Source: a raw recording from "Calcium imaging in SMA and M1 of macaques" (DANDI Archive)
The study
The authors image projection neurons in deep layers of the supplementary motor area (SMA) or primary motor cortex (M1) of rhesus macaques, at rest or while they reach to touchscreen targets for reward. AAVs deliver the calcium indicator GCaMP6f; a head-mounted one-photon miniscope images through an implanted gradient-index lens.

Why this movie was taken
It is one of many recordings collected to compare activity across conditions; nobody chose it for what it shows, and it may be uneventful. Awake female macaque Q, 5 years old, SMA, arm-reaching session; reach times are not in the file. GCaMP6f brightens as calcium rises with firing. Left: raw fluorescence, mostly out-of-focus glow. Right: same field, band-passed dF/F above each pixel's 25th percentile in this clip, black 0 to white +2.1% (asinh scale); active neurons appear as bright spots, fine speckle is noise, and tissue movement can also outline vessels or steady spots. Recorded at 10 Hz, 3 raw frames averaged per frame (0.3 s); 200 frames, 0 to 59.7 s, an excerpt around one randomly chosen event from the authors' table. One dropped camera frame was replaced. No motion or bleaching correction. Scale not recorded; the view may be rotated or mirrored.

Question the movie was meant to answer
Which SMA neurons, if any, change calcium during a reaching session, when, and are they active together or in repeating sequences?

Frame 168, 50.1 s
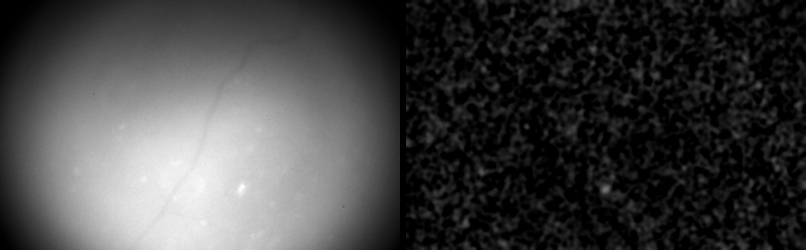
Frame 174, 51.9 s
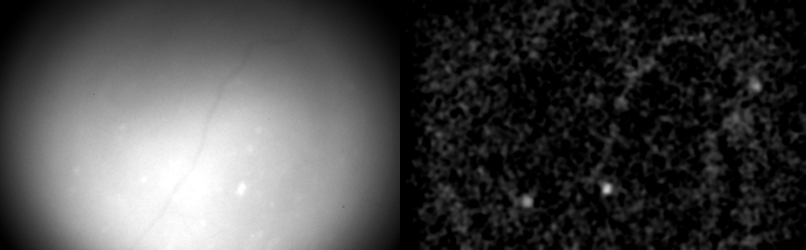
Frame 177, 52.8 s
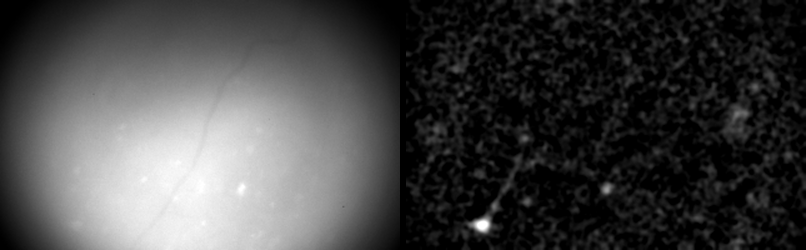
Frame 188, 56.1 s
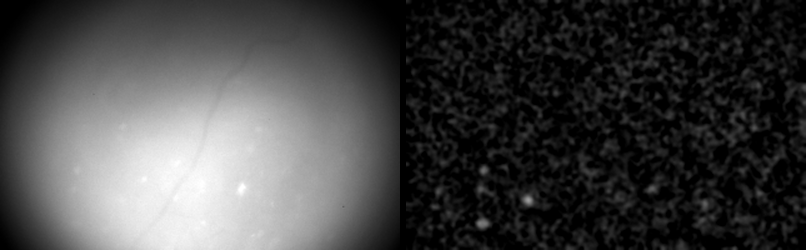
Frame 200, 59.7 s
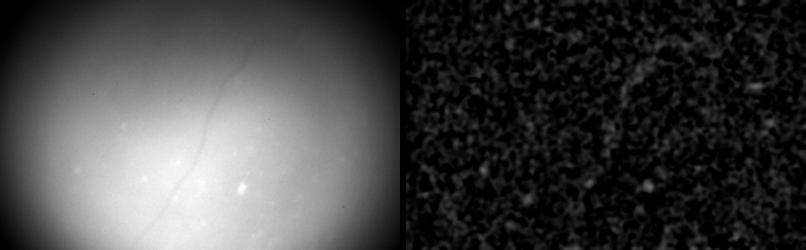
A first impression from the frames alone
One neuron shows a calcium signal along a long process in one burst but barely or not at all in an earlier burst. Seen: the soma and a thin process light together at 52.5-52.8 s, and the process is patchy by 53.4 s and gone by 54.0 s while the soma stays raised for seconds. The same soma bursts clearly at 17.7 s with at most a hint of the process. Known: dendritic calcium depends on how well spikes back-propagate and on local dendritic spikes, and both vary with firing rate and input. Inference: the second burst may have recruited the dendrite in a way the first did not, which would be unusual to see in a one-photon recording from an awake macaque. A simpler explanation is that the 52.8 s burst was larger and lifted a dim process above noise. Display clipping prevents a direct comparison here.

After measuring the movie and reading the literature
Thin neuron branch lit in both calcium bursts
A thin branch of one monkey cortical neuron that seemed to light up in only one of two activity bursts in fact brightened in both, more weakly in the smaller one, and two bursts are too few to show that the branch was switched on selectively.

The claim needs many bursts of one cell; the clip has two. It asks whether a thin process was recruited in the second (52.8 s) and not in the first (17.7 s).

Seen: the process is real. It appears in both panels, at 8.5-9 times quiet noise in frame 177. Displaced paths (301) and paths rotated about the same soma (26) stay far below it. It follows no vessel and in-plane motion was unremarkable.

Seen: it carries signal in 2 of 2 bursts. In the first, the four-frame mean is 4.8-5.8 times noise, positive in 6 of 6 segments, and about five times the best rotated path. Before motion regression it only equals the best of 301 displaced paths. So the branch was not silent in the first burst.

Against a constant coupling: the process/soma ratio is nominally higher in the second burst, 0.145+-0.014 against 0.099+-0.020 over four frames and 0.19 against 0.07 in single frames, the latter picked for brightness. The process fades faster than the soma, so the ratio depends on burst shape. With one soma-derived drive and a process decay of 0.6-0.9 s, which the data prefer, the gains differ by 0.9-1.8 SD; at 0.05-0.3 s they differ by 2.2-3.4. No model fits well: residuals of 2-3 SD remain at frames 60 and 177. Mild supralinearity therefore stays open.

Other cells give limited help. One monkey F cell shows no rise of ratio with burst size, but its soma saturated in the large burst; an unsaturated ring gives 0.151+-0.012 against 0.182+-0.050. One cell in rec_16120159 has a ratio that falls through a single ramp. So ratios vary, without evidence of recruitment by larger bursts.

Could processing produce it? Averaging three frames cannot draw a line, but blurs timing below 0.3 s. The band-pass halo is excluded by the rotated paths, and the left panel shows the same process. The excerpt limits us to two bursts. A focus change cannot be measured; the field brightened just before the second burst.

Nearest paper opened: mouse layer 5 two-photon work with correlated soma and dendrite, attenuation of small events and faster dendritic kinetics. The source paper's passages do not analyse processes and dendritic segments were excluded. What is left is one more example, by one-photon imaging in one macaque SMA cell.

Conclusion: a genuine coupled soma-process signal; burst-selective recruitment is not supported. That the process is a dendrite, and why it fades fast, are untested inferences.

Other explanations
1. Mild supralinear propagation or indicator nonlinearity, about 18%. For: burst-2 ratio nominally higher; excess at frame 177. Against: gain difference only 0.9-1.8 SD at the best-fitting decays; a power of 1.5 improves little on linear (chi2 15.2 vs 16.2, 8 frames), powers 3-4 are worse.
2. All-or-none dendritic recruitment only in burst 2, about 3%. For: near one-frame peak. Against: process signal in burst 1, path-specific.
3. Focus change sharpening the process at 52.8 s, about 6%. For: field brightening at frame 174; no z measurement. Against: process absent at 174-175 and rises with the soma.
4. Soma halo from the band-pass, vessel or motion edge, about 1%. Against: rotated paths around the same soma, profile and shifts.
5. Another cell's neurite, about 2%. Against: locked to this soma in 2 of 2 bursts. A spot near the far end (y 138, x 120) also rises in both (z 4.0; 4.4-5.0) and at other times; unassigned, probably a second cell.

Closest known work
Nearest: PMC6974354 (opened at passages; mouse V1 layer 5, two-photon). Same: soma and dendrite transients highly correlated, smaller somatic events attenuate along the dendrite, dendritic kinetics faster. Differs: many cells and events, mouse, two-photon. Left as new here: only that such a signal is visible near the soma in one macaque SMA cell by one-photon miniscope.
PMC8211867 (opened at passages): two-photon imaging of superficial apical dendrites in macaque premotor/M1, away from somas.
PMC8329299 (opened at passages): commentary on that work and on one-photon prism imaging in macaque PMd; passages read make no soma-process comparison.
PMC6664352 (opened at passages): review; slower soma decay expected from volume; back-propagating spikes as a dendritic calcium source.
Beaulieu-Laroche 2019 known only through; not opened.

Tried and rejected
Motion and brightness regression. Paths retraced on other frames (the first-burst path lowers the 177 ratio to 0.143). Power-law fits. Saturation and noise checks in this movie. Wrong coordinates for rec_16120152 in a check, redone in a check. A check's unsaturated-looking ratios (0.056, 0.054; 'three-fold' size difference) are withdrawn as a clean test because a check found saturation in frames 1-14; the size difference is a lower limit. Some of its control lines reached z -2.6 to -3.0, so quiet-frame noise understates error near a bright soma. Second process of that cell: 0.022+-0.004 and 0.027+-0.013. Cross-movie cell identity: registration score 0.41, not claimed.

